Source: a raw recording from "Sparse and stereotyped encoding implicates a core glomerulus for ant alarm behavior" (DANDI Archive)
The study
The authors image odour-evoked calcium responses in the antennal lobe, the brain's first smell centre, of living clonal raider ants (Ooceraea biroi), asking how alarm pheromones are represented across its glomeruli and how alike this is between individuals.

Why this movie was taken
It is one of many recordings, in the unilateral alarm pheromone set; others used other alarm pheromones, general odorants or paraffin oil (negative control). A worker 97-104 days into adulthood received 48% 4-methyl-3-hexanol, an ant alarm pheromone, from 2.3 to 7.3 s. Olfactory sensory neurons express GCaMP6s (ObirOrco-QF2, 15xQUAS-GCaMP6s), brighter as calcium rises; their axons end in the glomeruli. Two-photon imaging of the right lobe; up is lateral, right is anterior. Left panel: fluorescence, dim planes brightened. Right panel: largest dF/F among planes against the first two volumes, black 0% or less to white +300%; falls are not shown. Each frame is a maximum projection of 8 planes, 15 µm apart (35-140 µm deep), so depth is lost. 40 frames, about 1.2 s apart, 0-47.18 s; 0.385 µm per pixel. Sideways shifts were corrected; movement or drift in depth can cause speckle, patches or bright edges at right. Bleaching was not corrected.

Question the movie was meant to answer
Does calcium in the antennal lobe change around this odour, and if so where, when and for how long?

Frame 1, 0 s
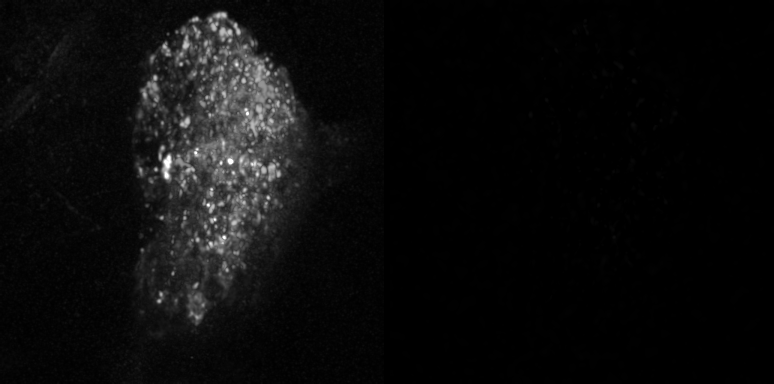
The antennal lobe is at rest, about two seconds before the alarm pheromone arrives. Olfactory sensory neurons in the antenna send their axons here, and in insects generally those expressing the same odorant receptor converge on the same glomerulus, so an odour's identity becomes a spatial pattern of active glomeruli. Clonal raider ants have roughly 500 glomeruli, which makes this a densely packed map. When an odorant opens receptor–Orco channels, the neurons fire, calcium enters their terminals, and transmitter release excites projection neurons and local interneurons. GCaMP6s is in the sensory neurons, so it reports this input rather than the lobe's output.

The experiment asks whether 4-methyl-3-hexanol, a signal of danger from nestmates, engages a few dedicated glomeruli or many.

Resting GCaMP6s outlines the elongated lobe, filled with sensory axons from its lateral to its medial end. Its many bright spots probably reflect dense terminals, high indicator content or autofluorescent granules; brightness alone does not show that they are active. The dF/F map is almost black, with only faint scattered specks and no glomerulus-sized patch. That is partly built in, because this volume helps define the baseline, so the map cannot reveal steady spontaneous activity.

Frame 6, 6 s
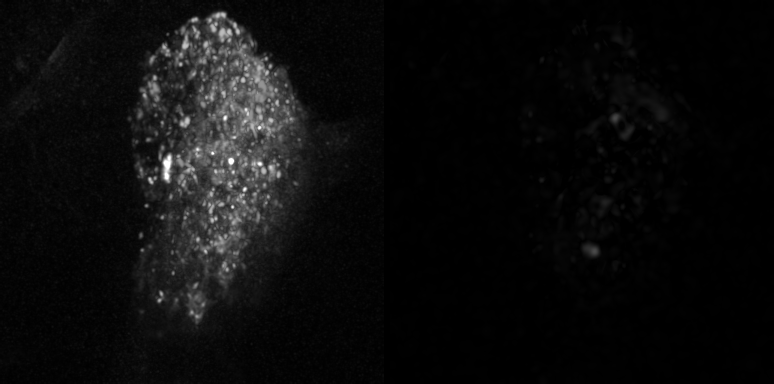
The lobe has barely begun to respond to the alarm pheromone, almost 4 s after the nominal odour onset. The likeliest start is a broad, faint rise toward the lobe's anterior edge, about +25% at 6 s after staying below +10% until then. Odour probably takes several seconds to travel from valve to antenna: in this ant's other recording with the same odour the same region also starts to brighten near 6 s, and so does the strongest anterior site in other ants, even at 3%. A weakly sensitive receptor would not give one lag at every dose.

A compact, glomerulus-sized patch in the medial half of the lobe is a poor candidate for odour input. It appears in the volume beginning around nominal onset, reaches about +60% by 4 s and then stays flat, while a weaker neighbour fades by 4 s; the ant's other recording shows no such patch. Fine speckle across the lobe appears in the same volume as the raw bright spots shift slightly. Spontaneous firing in one receptor class, or a small movement of the tissue in depth, fits better than recruitment by 4-methyl-3-hexanol. A second focus, more lateral, is clear by 5 s but partly ring-shaped and lies among the speckle, so movement probably contributes there too. Most of the lobe stays near baseline.

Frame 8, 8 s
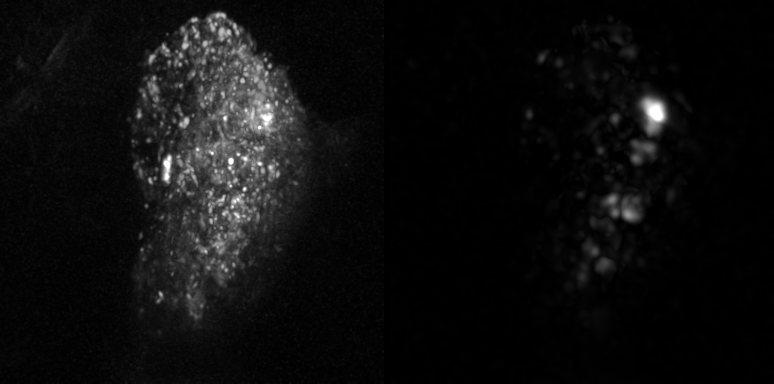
The alarm pheromone now drives strong input to a limited set of glomeruli, with one dominating. The faint anterior rise seen earlier brightens sharply by 7 s and reaches the +300% ceiling at its core by 8 s. It also stands out in raw fluorescence, which favours calcium entry over a ratio artefact. This site probably reads the odour rather than the air flow, because the related alarm alcohol 4-methyl-3-heptanol, delivered the same way to this ant, leaves it below about +20%.

Weaker glomerulus-sized patches rise together in the middle and medial lobe, some separated by dark seams, so several receptor classes are probably responding with different sensitivities. The mid-lobe site responds to both alcohols in this ant. Much of the posterior and lateral lobe stays near baseline. The medial patch present since odour onset does not strengthen while its neighbour overtakes it, again setting it apart from the odour response; the ring-shaped focus loses its medial limb but keeps its bright lateral spot.

Calcium is still climbing after the nominal odour end at 7.3 s. Since the steep rise began only 4-5 s after nominal onset, as in this odour's other recordings, the odour is probably reaching the antenna late and is still present; slow GCaMP6s adds a smaller delay.

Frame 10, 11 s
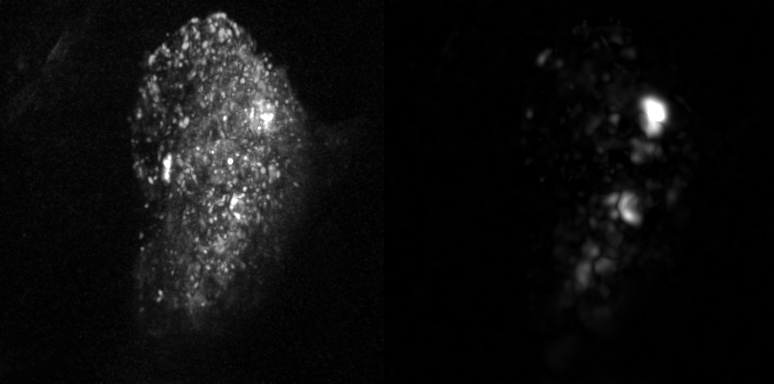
The alarm pheromone input reaches its peak, and the active glomeruli begin to differ in timing. The dominant anterior glomerulus remains at the +300% ceiling; its saturated area doubles by 10 s and then holds. Raw fluorescence there is highest near 10 s and slightly lower at 11 s, so calcium at the core has stopped climbing, while the adjoining medial part still brightens a little. The peak lies past the nominal odour offset but only about 4 s after the rise began. A 5 s pulse reaching the antenna several seconds late would explain that, so nothing yet requires the neurons to outlast their stimulus.

The large mid-lobe patch strengthens, most of it by 10 s, and now stands out in raw fluorescence, while the cluster between these two fades slightly. Different receptor sensitivities, or inhibition from local interneurons onto the terminals, could explain the divergence.

Farther medially, one patch grows beside another that does not. Raw texture there shifts by 10-11 s, so slight tissue movement may contribute, as it may to the mid-lobe patch's crescent shape. Most of the lobe still receives little added input.

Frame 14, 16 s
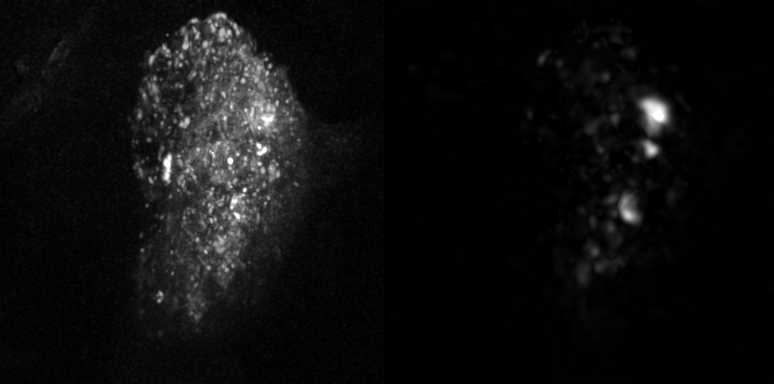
The alarm pheromone response has begun to subside, but calcium clears unevenly. From about 12 s the dominant anterior glomerulus recovers: its saturated core shrinks toward its anterior edge and its medial part dims, and the bright haze there in raw fluorescence weakens. The mid-lobe patch dims only slightly, and the medial patches lose roughly a fifth to two fifths of their rise, remaining visible. As odour-driven firing falls, pumps and exchangers probably remove calcium from the sensory terminals. The decline spans several seconds, slower than GCaMP6s decay alone would usually give, so some firing or lingering odour probably persists.

One site goes the other way. Within the fading cluster medial to the dominant glomerulus, a compact focus emerges at 13 s and climbs to about +190% by 16 s. It could be late or rebound input, but it coincides with a sharp, hooked bright spot in raw fluorescence, the raw texture around it changes in the same volume, and this ant's other recording with this odour shows no late rise there. A bright structure drifting in depth is therefore more likely than new odour input, although a spontaneous rise cannot be excluded.

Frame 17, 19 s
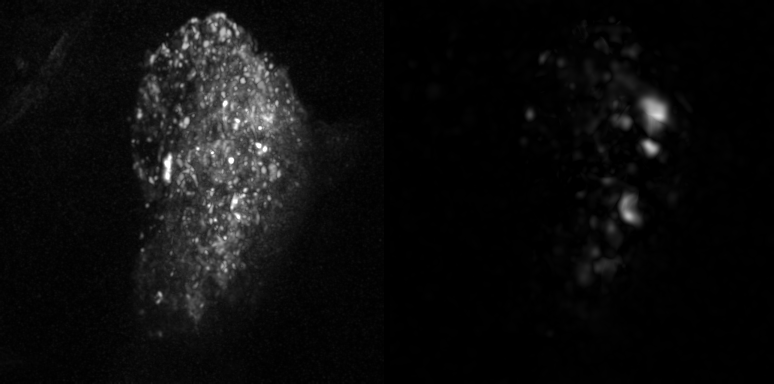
The dominant anterior glomerulus keeps losing calcium, as expected when alarm pheromone input wanes and its sensory terminals clear the ion. Its clipped core shrinks through 17 s and has largely dropped below the +300% ceiling by 19 s, while raw fluorescence there also dims. The mid-lobe patch declines more slowly and is still clearly elevated almost 12 s after nominal odour offset. The two sites probably differ in residual firing or calcium clearance, though clipping prevents a fair comparison of their rates.

Small foci also appear posterior to the dominant glomerulus and at the lobe's posterior edge. The former brightens abruptly between 17 and 18 s, together with a new sharp raw spot and fine streaks, so a depth shift is more likely than late recruitment. The compact focus that emerged at 13 s no longer grows, but persists over its sharp raw spot, leaving drift a strong possibility there too. Such shifts could also distort the apparent decay of true responses.

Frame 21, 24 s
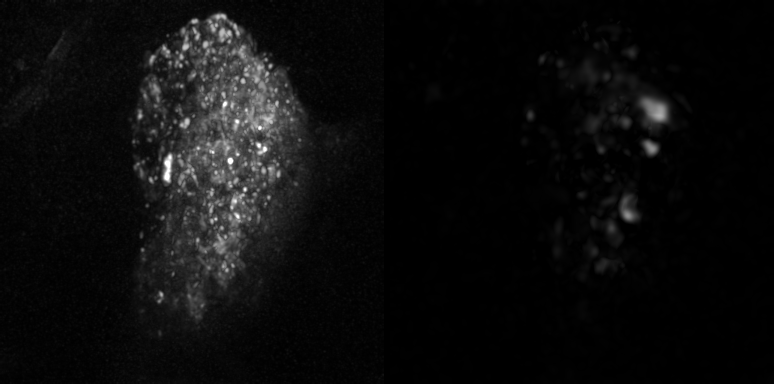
The sensory terminals are still clearing calcium, so the alarm pheromone's imprint is shrinking without spreading to new glomeruli. The dominant anterior glomerulus is now well below the +300% ceiling but remains strongly elevated, around +170%, nearly 17 s after nominal odour offset. The mid-lobe patch dims first at its medial end, while its posterior limb holds until 22 s and then weakens abruptly, keeping the crescent shape. Such a long tail probably reflects residual odour or continued firing on top of slow calcium extrusion; in fruit flies too, some olfactory receptor axons keep raised calcium after an odour ends [PMC5960692].

The medial extension of the dominant glomerulus persists through 22 s, then largely disappears by 24 s. It could be a neighbouring glomerulus shutting off, but a small streak lateral to the mid-lobe patch fades at the same step and raw mid-lobe spots change, so a depth shift probably contributes. The abrupt loss in the mid-lobe's posterior limb belongs to this step as well, so it does not show that this site recovers faster than the anterior one. The compact focus between the two main sites dims about as much as they do, while the faint posterior and lateral patches fluctuate without a convincing new response.

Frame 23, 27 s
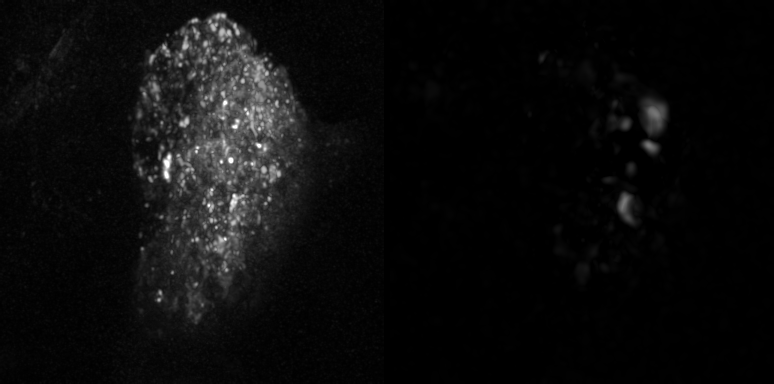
The sensory terminals keep losing calcium, and two main sites of the alarm pheromone response outlast almost everything else. Nearly 20 s after nominal odour offset, the dominant anterior glomerulus is dimmer but still about +100% at its core, and the brightest part of the mid-lobe crescent now matches it. By 27 s the raw bright spots move back toward their resting arrangement, so the tissue is probably close to its starting depth again. The faint lateral and posterior patches largely vanish with that return, which marks much of them as movement artefacts, while the two main sites remain and so most securely report calcium. Weak medial patches sink toward baseline, as weakly driven inputs recovering early would.

The dominant glomerulus's medial part, which disappeared at 24 s, is back by 25 s. The small streak lateral to the mid-lobe patch returns in the same volume, as does the mid-lobe's posterior limb. The loss at 24 s was therefore probably a brief depth shift, not a neighbouring glomerulus shutting off. The same movement probably contributes to the anterior core's abrupt dimming by 25 s, so its true calcium decay is likely smoother. The compact focus between the two sites fades modestly.

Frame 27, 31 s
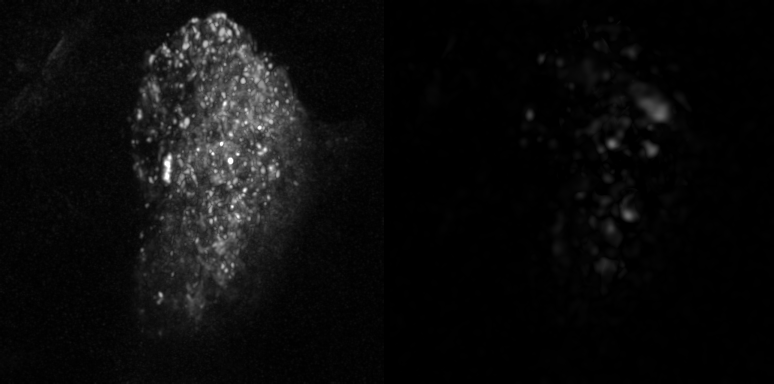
The alarm pheromone response is still subsiding, but movement of the lobe now hides much of its course. Almost 24 s after nominal odour offset, calcium remains visibly raised in the dominant anterior glomerulus. The mid-lobe patch fades more, its crescent thinning until mainly its medial end is left. Continued calcium clearance from the sensory terminals probably underlies part of this.

The step between 28 and 29 s is too coordinated for clearance alone: the dominant glomerulus loses its medial part and extends posterolaterally, the crescent narrows, and a focus appears posterior to the compact one. Small foci then multiply through the lobe to 31 s while the sharp spots in raw fluorescence rearrange, including loss of a bright mid-lobe cluster. A depth shift explains this better than new receptor classes joining so late, although spontaneous activity in a few glomeruli remains possible. Unlike the brief shift at 24 s, this one has not reversed, so decay rates from here on are unreliable.

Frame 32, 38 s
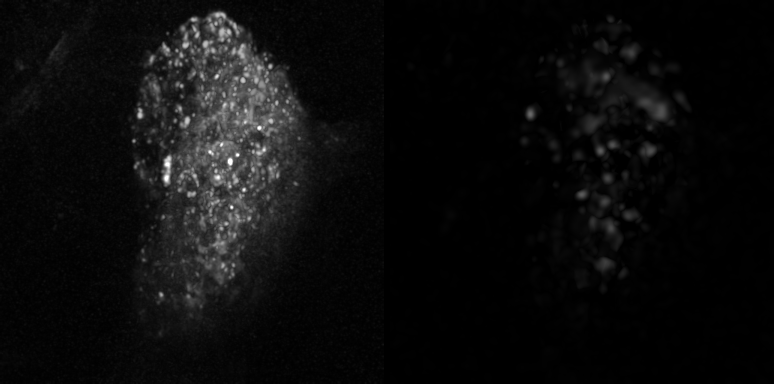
The original alarm pheromone pattern is dissolving: its second main input has almost recovered, or has moved out of view. The mid-lobe crescent shrinks to a compact spot by 33 s, and by 38 s it is no brighter than the small foci around it. The dominant anterior glomerulus dims only gradually and is still raised about 30 s after nominal odour offset. Residual firing and slow calcium extrusion could sustain it, but tissue drift now contributes too much to separate them.

Meanwhile a faint band lengthens posterolaterally from that glomerulus, a diffuse patch strengthens in the lateral lobe, and foci persist or brighten from the posterior edge to the medial lobe. Late spontaneous or modulated input could produce some of the broader rises. However, they build gradually across unrelated regions while sharp raw spots rearrange, which better fits continuing depth drift. Because the map hides falls, drift that redistributes brightness can look like recruitment, so these rises are not good evidence that the odour response has spread.

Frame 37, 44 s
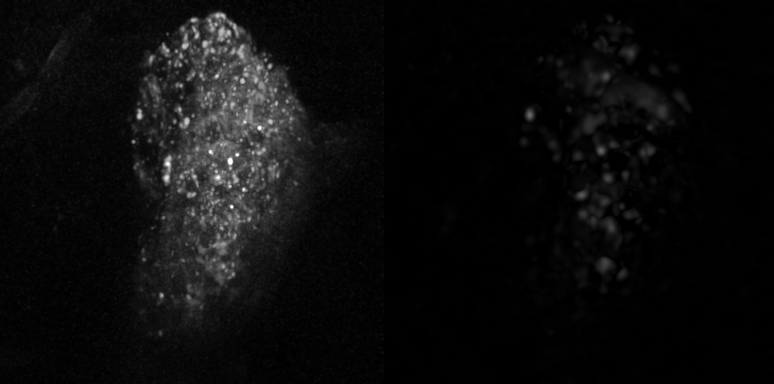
The last clear part of the alarm pheromone response is now almost gone. The dominant anterior glomerulus is still above baseline at 40 s, but by 44 s, nearly 37 s after nominal odour offset, its core has faded almost to the level of the faint band beside it. The sensory terminals have probably extruded most of the extra calcium, although depth drift could also have carried part of this glomerulus between imaging planes.

The band itself barely dims while the core falls, so the two probably do not share one calcium signal. It may be displaced tissue, or a separate weak input. Most other foci, including those at the posterior edge and in the medial lobe, stay in place with nearly constant brightness, and the raw bright spots also hold their arrangement. This plateau fits a lobe that has settled at a slightly different depth from its baseline better than neurons still firing to odour, though steady tonic input cannot be excluded. No new odour-like response appears.

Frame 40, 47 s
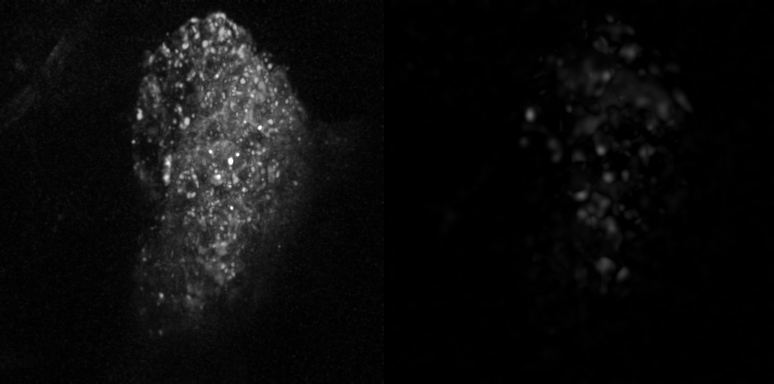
By the end of the recording, about 40 s after nominal odour offset, the lobe has nearly lost its alarm pheromone response. The dominant anterior glomerulus is down to about +40%, no more than many of the foci around it, so this remainder need not be odour-driven calcium. The faint band beside it holds at about +25% along most of its length and dims only next to the core. That steadiness still favours displaced tissue or a separate weak input over a shared calcium signal. Sharp foci elsewhere hardly change, and raw spots largely hold their arrangement, again fitting a settled displacement better than continuing odour input.

Across the movie, calcium did rise around this odour, in a few sites rather than lobe-wide: most securely the anterior glomerulus, then the mid-lobe patch. Both began rising near 6-7 s, peaked near 10-12 s and declined over tens of seconds, with drift blurring the exact duration. This ant's other recording with this odour drives both sites again, whereas 4-methyl-3-heptanol drives the mid-lobe site but hardly the anterior one. These few recordings cannot show that either input is specific to alarm pheromone.

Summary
The ant's olfactory sensory neurons carry odour information from antenna to antennal lobe, where each glomerulus probably gathers axons from one receptor class. GCaMP6s reports calcium in these axons, so the movie shows the lobe's input. The dF/F map was nearly blank at 0 s. A few weak patches appeared around nominal odour onset, but they came with speckle and are probably spontaneous or due to movement. The response proper began faintly near 6 s; an anterior glomerulus brightened sharply by 7 s, reached the +300% ceiling at 8 s and was widest at 10-11 s. A mid-lobe patch strengthened and weaker medial patches were visible, while most of the lobe received little added input. The anterior core began to recede from about 12 s and had left the ceiling by 19 s. Both main sites were still near +100% at 27 s, when the tissue was closest to its starting depth and most faint patches vanished. The mid-lobe patch sank into the surrounding foci by 38 s, and the anterior site was almost gone by 47 s. Single foci appearing at 13 and 18 s, and many from about 29 s, probably reflect depth drift more than recruitment.

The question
Largely answered for this ant. Calcium rose around this odour in a few glomerulus-sized sites: most securely the anterior one, then the mid-lobe patch, with weaker medial input. The contrast between 0 and 11 s shows where, and raw fluorescence also brightened at both main sites. The rise began about 4 s after nominal onset and peaked near 10-12 s. The signal fell to about half by 25 s, was weaker at 31 s and nearly absent at 47 s, so it lasted roughly 25–35 s. Clipping hides the anterior peak, and drift makes exact durations and late, faint sites unreliable. The same two sites responded in this ant's other recording with this odour. Air flow alone is an unlikely cause at the anterior site, because 4-methyl-3-heptanol given the same way barely moved it; the mid-lobe site responded to both alcohols, so paraffin-oil trials are still needed there.

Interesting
First, calcium rose several seconds late and stayed high for tens of seconds. The lag was nearly identical in this ant's other recording and in three other ants, one at 3%, so it probably reflects odour travel to the antenna, and the climb past 7.3 s may still be within the delayed pulse. The slow decline recurred in all of them. I am fairly sure of the persistence, not its cause: lingering odour, continued firing or slow calcium extrusion. A photoionisation detector beside the antenna, with antennal recordings, would separate these.

Second, in this ant the two alarm alcohols differed at one glomerulus: 4-methyl-3-hexanol drove the anterior site past +300%, while 4-methyl-3-heptanol left it below about +20% but raised the mid-lobe site to about +90%. Different receptor tuning would explain this. I am moderately sure, with only two recordings of one odour and one of the other. Repeated interleaved trials of both, at several concentrations, would test it.

Third, the mid-lobe patch was brightest along a crescent from about 11 to 30 s. Sensory terminals may occupy only part of that glomerulus, or two glomeruli may abut. My confidence is low, because the ant's other recording shows a lumpy patch there instead, and projection and drift can make crescents. Finer depth sampling with a stable structural marker would decide.

